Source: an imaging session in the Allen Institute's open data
# Strong gratings turn most inhibitory cells down in the visual cortex of a running mouse

A strong visual stimulus is expected to recruit inhibition in the visual cortex. In this mouse, which ran almost without pause for an hour, most inhibitory neurons did the opposite. They were active in front of a plain grey screen, and a high-contrast grating turned 83% of them down. Only 11% were driven upward. That minority came in two kinds, one that answered mainly slow motion and one that kept responding up to the fastest motion shown, and the two were concentrated at different depths.

The simplest reading is that the few inhibit the many. Some of the evidence supports it. But the majority also fell at moments when the minority was doing very little, so a second mechanism is probably at work.

## The circuit and the experiment

Other work divides the inhibitory neurons of the upper cortex into a few families. Parvalbumin (PV) cells inhibit the cell bodies of excitatory neurons and broadly follow local activity. Somatostatin (SST) cells inhibit dendrites and other interneurons, and respond well to large patterns. VIP cells are active during running and mainly inhibit SST cells, which inhibit them in return. Further types, such as neurogliaform cells, are common near the surface.

Here the calcium indicator jGCaMP8s was targeted to all inhibitory families in a seven-month-old male mouse. Cells are therefore grouped by what they did, and every family name attached to them below is a guess. Excitatory neurons were not recorded.

The account rests on 340 cells in primary visual cortex, at seven depths from 62 to 288 µm, within a column 400 µm wide. Each was sampled about 11 times a second. Probable duplicates and an unstable plane at the surface are left out. So are about a third of the cells, which were disturbed by periodic jumps of the image; including them barely changes the proportions.

The mouse belonged to a learning study but had no task on this day. It watched 1,094 coarse drifting gratings (0.04 cycles per degree), each lasting 2 s with 1 s of grey in between, moving in eight directions. One block varied contrast from 5% to 80% at a drift rate of 1 Hz. The next held contrast at 80%, called "strong" here, and varied drift rate from 1 to 15 Hz. After six minutes of grey, both blocks ran again. Occasionally a grating was skipped, leaving a blank trial. The mouse was moving 98% of the time, at a median speed of 20 cm/s.

The logged grating times were 20 s early in all four blocks, so onsets are placed by the cells' responses. The assignment of contrast, rate and direction to each grating is inferred. The cells' fluorescence rippled at 1, 2 and 4 Hz for the gratings assigned those rates, but the absolute directions could not be confirmed.

Responses are given in points, meaning per cent of a cell's mean fluorescence over the hour. Unless stated otherwise, they compare the last second of a grating with the moment before it began.

## Five cells in six prefer the grey screen

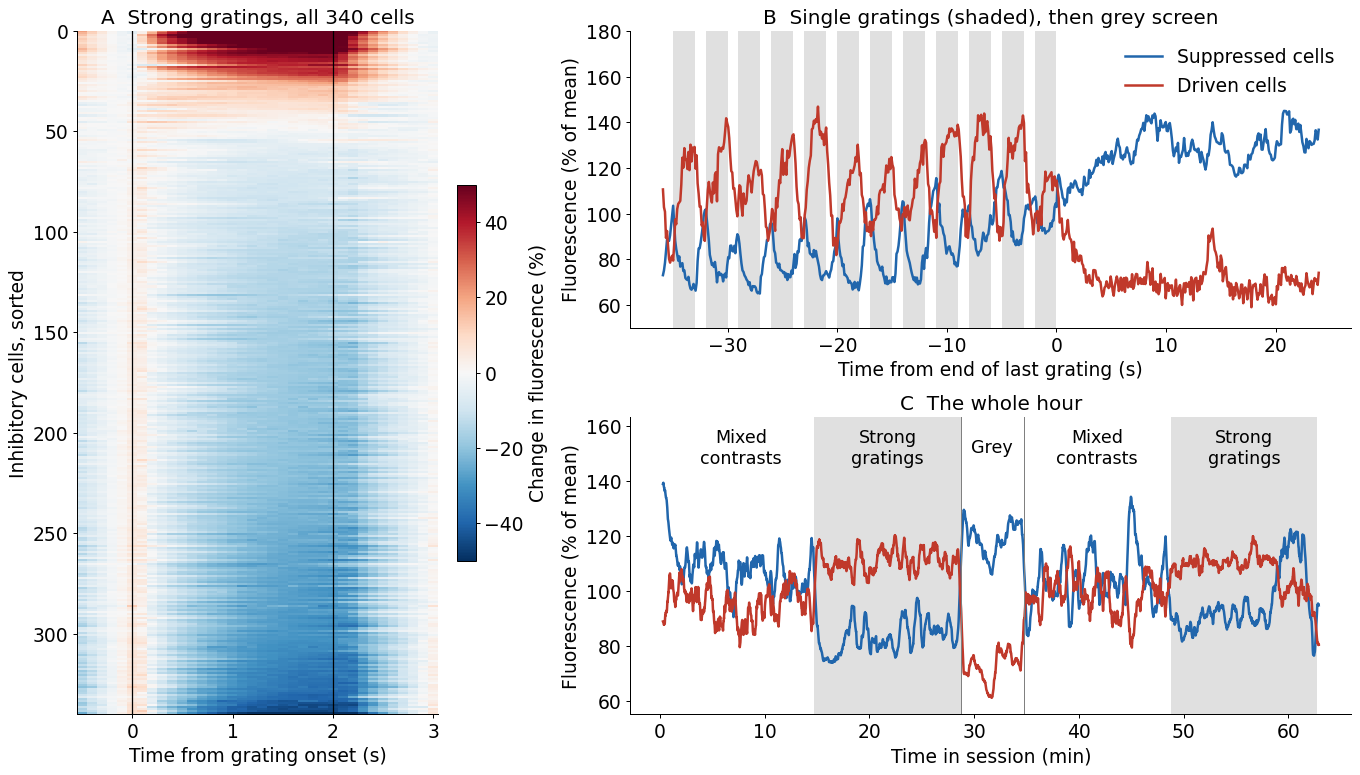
Strong gratings suppressed 283 of the 340 cells and drove 37, judged against both the preceding grey and the blank trials. With trial times shifted at random, the typical count was zero. The median suppressed cell fell by 19 points and the median driven cell rose by 36. The two groups alternated visibly, grating by grating (panel B).

The suppressed share was 75% at 1 Hz and 86% at 8 to 15 Hz. Over all rates, suppressed cells made up 78% to 90% of the cells at every depth. Driven cells were 7% of those shallower than 200 µm and 15% of those deeper.

The high activity on grey was more than a brief rebound. It lasted through all six minutes of grey screen (panel C). During the fastest gratings, the median suppressed cell was 36% dimmer than in that long grey period. In the one-second gaps between gratings these cells were still climbing back when the next grating arrived.

Slowing of the mouse does not explain the fall, because 283 cells were also suppressed on the trials in which it sped up. The surrounding mesh of labelled axons and dendrites, the neuropil, dimmed too, and its light contaminates the cells. Yet 244 cells were still suppressed when all of that light was subtracted, and 304 when none was. One measure gave a much lower count: inferred firing events, which probably capture steady firing poorly, fell below the blank level in only 93 cells.

So large a majority is unexpected. Bugeon and colleagues (Nature, 2022) identified interneurons at similar depths by their genes. They found the small Sncg family uniformly suppressed by gratings, and the other families predominantly excited. Their gratings were finer, lasted half a second and were centred on the cells' receptive fields. Millman and colleagues (eLife, 2020) used full-screen gratings as coarse as the ones here, and found SST cells driven by high contrast and VIP cells suppressed by it.

The driven cells are thus plausibly SST cells. But VIP cells are only about a fifth of upper-layer interneurons, so unless labelling was very uneven the suppressed group must include other families, probably PV cells among them. One guess is that the whole local network of an alert mouse is active on grey, and that a large grating pulls it down. Neither the size of the grating nor its position relative to these cells' receptive fields is known, and both could matter.

## Contrast shifts activity gradually from the many to the few

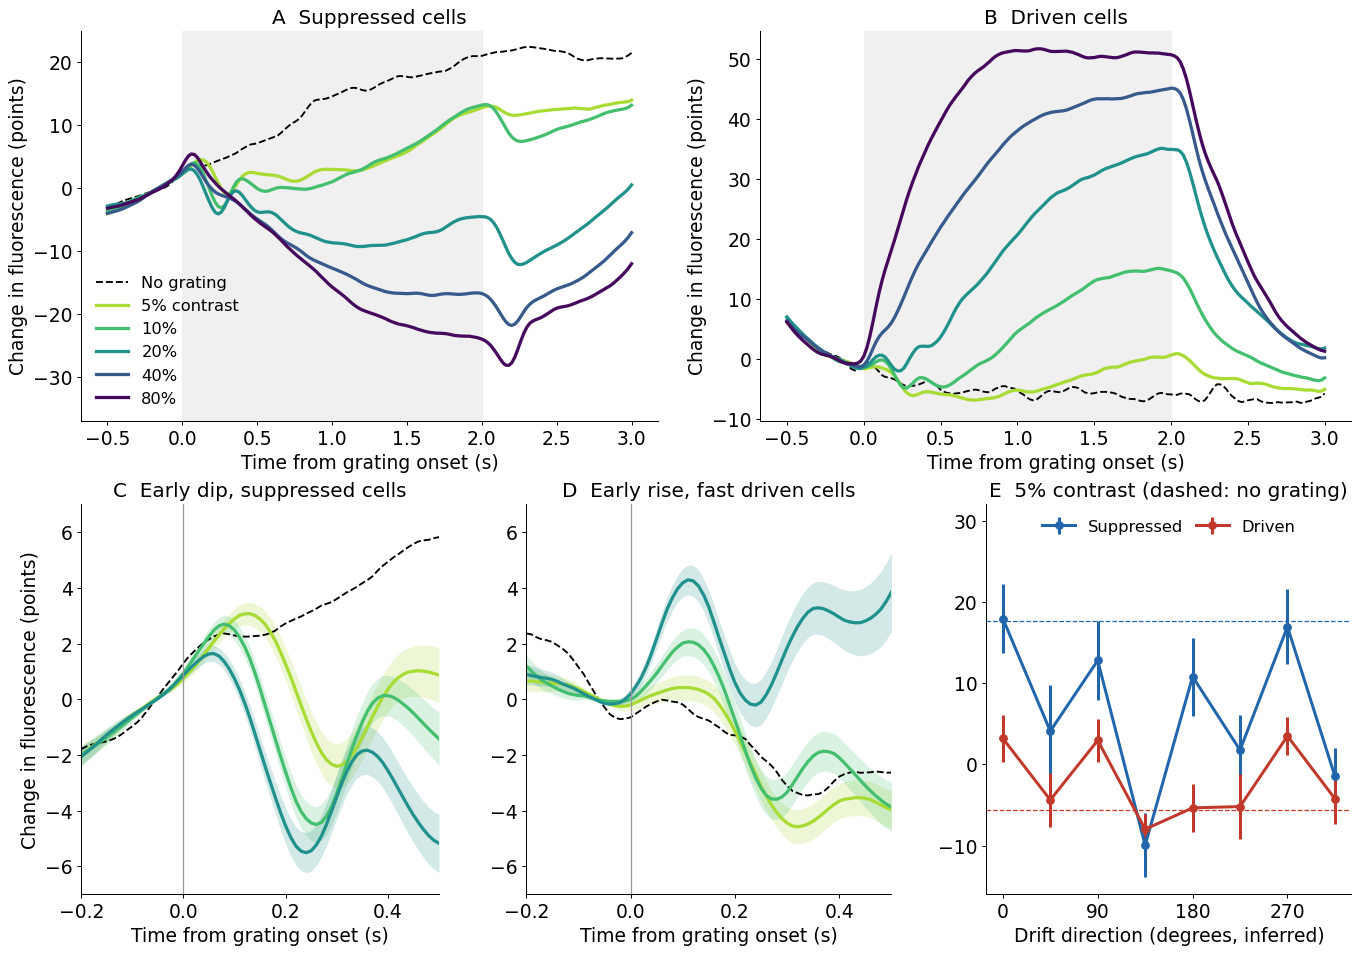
The driven cells changed by −2, +11, +30, +42 and +50 points as contrast doubled from 5% to 80% (panel B). Contrast also set their pace. They reached half of their peak in 0.3 s at 80% contrast, 0.9 s at 20% and about 1.2 s at 10%. Slow recruitment by weak input would suit SST cells, whose excitatory synapses are known to strengthen during sustained firing.

Over the same contrasts the suppressed cells changed by +7, +7, −8, −16 and −22 points (panel A). The first two values look like a preference for faint gratings. On blank trials, however, these cells rose by 17 points as they recovered from the previous grating. As a group they were held back even by 5% contrast.

The relation between the groups changed with contrast as well. On grey, their spontaneous fluctuations went together, with a correlation of +0.54 after allowing for running speed. Across repeats of the same strong grating, their levels correlated at −0.33. The drop is secure, but whether the groups truly opposed each other depends on how much neuropil light is subtracted. With none subtracted the correlation went from +0.84 to +0.49, and with all subtracted from +0.26 to −0.65.

This would happen if both groups shared a common input on grey, and the driven cells began to inhibit the rest once contrast recruited them. A weakening of the common input could also loosen the link.

## The faintest gratings hold the majority back with little help from the driven cells

Two observations fit that account poorly. The first is timing. A faint grating caused a quick dip in the suppressed cells, deepest at 0.30 s for 5% contrast, 0.26 s for 10% and 0.24 s for 20% (panel C). At 5% the cells fell by 4 points in under a fifth of a second, whereas on blank trials they kept rising. Full subtraction of the neuropil roughly halved the dip.

At 10% and 20% contrast, some driven cells acted early enough to contribute. The fast kind, described below, rose briefly by about 2 and 4 points at 0.1 s, just ahead of the dip (panel D). At 5%, however, the dip came with no detectable rise in either kind. A similar dip followed the end of the grating, about 8 points at 20% contrast, while the driven cells were falling too (panels A and B).

The second is orientation. At 5% contrast, horizontal and vertical gratings left the majority's recovery almost untouched, at +15 points. Oblique gratings abolished it, giving −1 point (panel E). This difference appeared in both contrast blocks, at similar running speeds, and had the same sign in 96% of suppressed cells. If the driven cells were responsible, they should have preferred the obliques. They did not: they gave −6 points for obliques and +1 for the others. The bias persisted with strong 1 Hz gratings, where obliques lowered the majority by 19 points and the others by 12.

One guess is that faint patterns withdraw some of the excitation that sustains the network on grey, perhaps already in the thalamus. Another is that the inhibition comes from cells deeper than, or beside, the imaged column. A few early spikes in the driven cells could also have escaped the indicator at 5%. The orientation effect rests on the inferred direction labels, and a property of the display cannot be excluded.

## The driven cells divide into slow and fast kinds

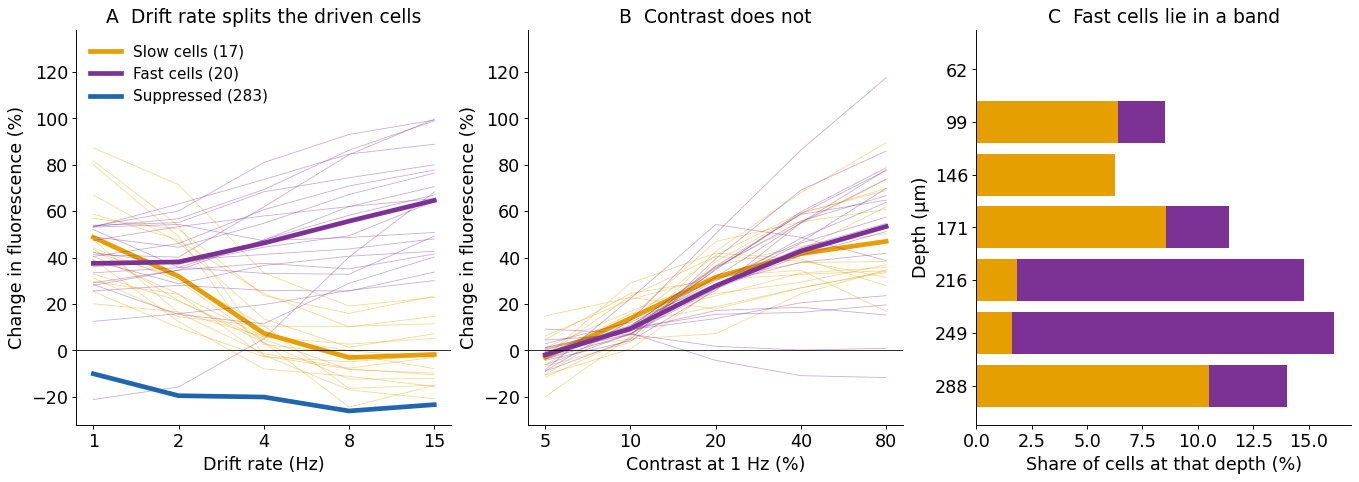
At 1 Hz the driven cells looked like one population, with closely similar average contrast curves (panel B). Faster motion split them (panel A). Seventeen slow cells rose by 49 points at 1 Hz, by 7 at 4 Hz, and not at all at 8 or 15 Hz. Twenty fast cells rose by 38 points at 1 Hz and by 65 at 15 Hz.

None of the 37 fell between the two kinds, although two of the excluded cells did. At 8 to 15 Hz, slow cells kept at most about a third of their 1 Hz response. Fast cells kept at least three quarters, apart from one that switched from suppression to excitation. All 37 cells fell on the same side of the divide in both drift-rate blocks, which began 34 minutes apart.

The kinds also differed in depth (panel C). Sixteen of the 20 fast cells lay at 216 or 249 µm, against 2 of the 17 slow cells. Slow cells lay both above and below this band. The band was noticed after the fact and rests on two planes, so it needs confirming in other mice. At least eight more cells, mostly shallow, were excited at 1 Hz without qualifying as driven overall, so the slow kind grades into the rest of the population and may be undercounted.

During strong gratings, each kind fluctuated mainly with its own. Trial-to-trial correlations averaged about 0.25 between slow cells and 0.30 between fast cells, but only 0.09 across kinds. They probably draw on different excitatory inputs. They could be two SST subtypes, or the fast cells could belong to another family altogether.

The majority's suppression deepened with drift rate, from 10 points at 1 Hz to 26 at 8 Hz, just as the slow cells dropped out. The fall at 1 Hz was smaller than in the contrast blocks because the cells started lower; they ended at the same level. If the recorded cells impose the suppression during fast motion, the fast cells are the candidates, and they are only 6% of the population.

## The few driven cells carry much of the direction signal

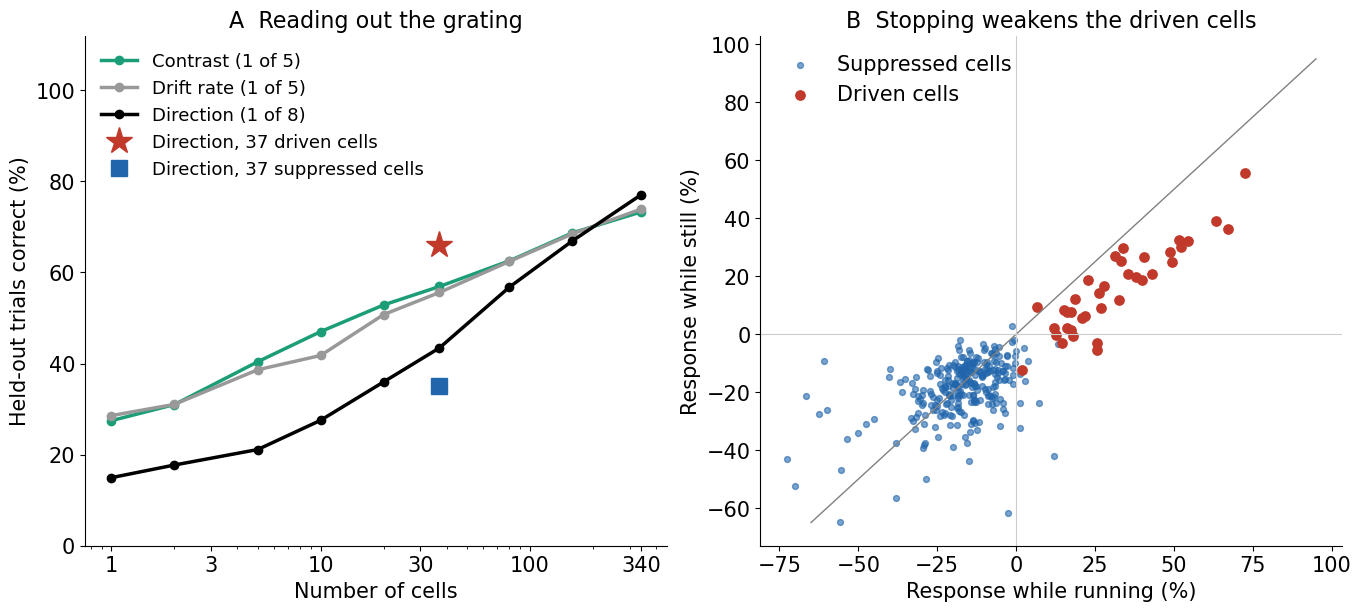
Grating direction measurably affected 279 cells, but usually weakly. For strong, slow gratings it accounted for 11% of the trial-to-trial variance in the median suppressed cell, 16% in fast cells and 36% in slow cells. Part of the slow cells' tuning was a common bias. At 1 Hz they rose by 58 points for horizontal and vertical gratings and by 38 for obliques, a difference the fast cells lacked.

Reading out the stimulus took many cells (panel A). On held-out trials, ten random cells identified the contrast 47% of the time and the drift rate 42%, where chance is 20%. All 340 reached 73% and 74%. For the direction of slow, clearly visible gratings, where chance is 12.5%, ten cells gave 28% and all cells 77%. Running speed alone gave 13%.

The 37 driven cells identified direction on 66% of trials. That matches 160 randomly chosen cells, or all 283 suppressed cells together. Thirty-seven random suppressed cells managed only 35%, although the 37 best tuned among them reached 53%.

The suppressed cells thus carry some direction information, alongside a large shared signal. During strong gratings their trial-to-trial fluctuations correlated at 0.37 on average, or about 0.2 with all neuropil light subtracted, as expected if they pool the same local activity. The driven cells probably receive more selective input.

## Faster running raises activity a little, but suppression does not need running

While the mouse ran, 200 cells were significantly more active when it ran faster, and none was significantly less active. The effect was small, about 1% of the variance in the median cell, and movement of the brain may contribute. Forty cells together predicted 11% of the trial-to-trial variation in speed, and all 340 predicted 32%.

The mouse made just three sustained stops, all in the last four minutes, and they covered 18 gratings. During them the median suppressed cell was 9% dimmer than during running earlier in that block, and 28% dimmer than in the unusually active running minutes around the stops. Gratings nevertheless pushed these cells down just as far, by 19 points when still and 18 when running (panel B). The driven cells' response was halved, from 31 to 16 points, and was smaller in 36 of the 37. Most of that loss came in the final and longest stop, so it may reflect falling arousal more than stillness itself.

Running is known to strengthen SST responses to large stimuli (Dipoppa and colleagues, Neuron, 2018), which fits the guess about the driven cells' identity. That suppression persisted while their response halved is a further hint that they are not its only source. It also shows that the majority can be suppressed without ongoing running, although the mouse had been still for less than a minute.

## The pattern hardly adapts

At 80% contrast and 1 Hz, the driven cells held their level through the grating: the median response at the end was 102% of that at 0.6 to 1 s. The suppressed cells carried a short trace of the past. After a grating of 40% or 80% contrast they sat 8 points lower during the next grating than after a faint one. By the grating after that, the difference had gone. Slow clearance of calcium may contribute to this.

Over the hour, responses were largely stable. Between the two drift-rate blocks, the driven cells' response on running trials stayed at 32 points, and the suppressed cells' went from −19 to −21. The pattern of responses across cells correlated at 0.96.

Two things did move. The slow cells' response, averaged over all drift rates, grew from 7 to 21 points during the first drift-rate block, and stayed near 20 in the second. And the suppressed cells' overall level was 12 points higher in the later block, when the mouse also ran faster and the focus had drifted by a few micrometres.

About half of that rise came from one episode near the end (first figure, panel C). For roughly two minutes between stops, the suppressed cells brightened at every depth and were as bright as on the long grey screen, although strong gratings continued and the mouse ran no faster than before. Each grating still lowered them, and the driven cells still responded. Something other than the stimulus can therefore move the majority about as much as the gratings do. Arousal is a candidate, but no pupil record was available to test it.

## What this session suggests

In this patch of cortex in one mouse, a strong grating shifted the balance among inhibitory cells. On grey, activity was spread across most of the population. With contrast, most cells dimmed while about one in nine rose, and with fast motion only about one in seventeen.

Calcium signals cannot say whether the total inhibition reaching excitatory neurons rose or fell. The most economical guess is that the grating lowers local excitation, partly through SST cells and partly by another route, and that most interneurons follow it down. That guess makes two testable predictions. Neighbouring excitatory cells should on average be quieter during these gratings than on grey, although Millman and colleagues rarely found individual ones suppressed. And silencing SST cells should weaken the deep suppression at high contrast while sparing the effect of the faintest gratings.

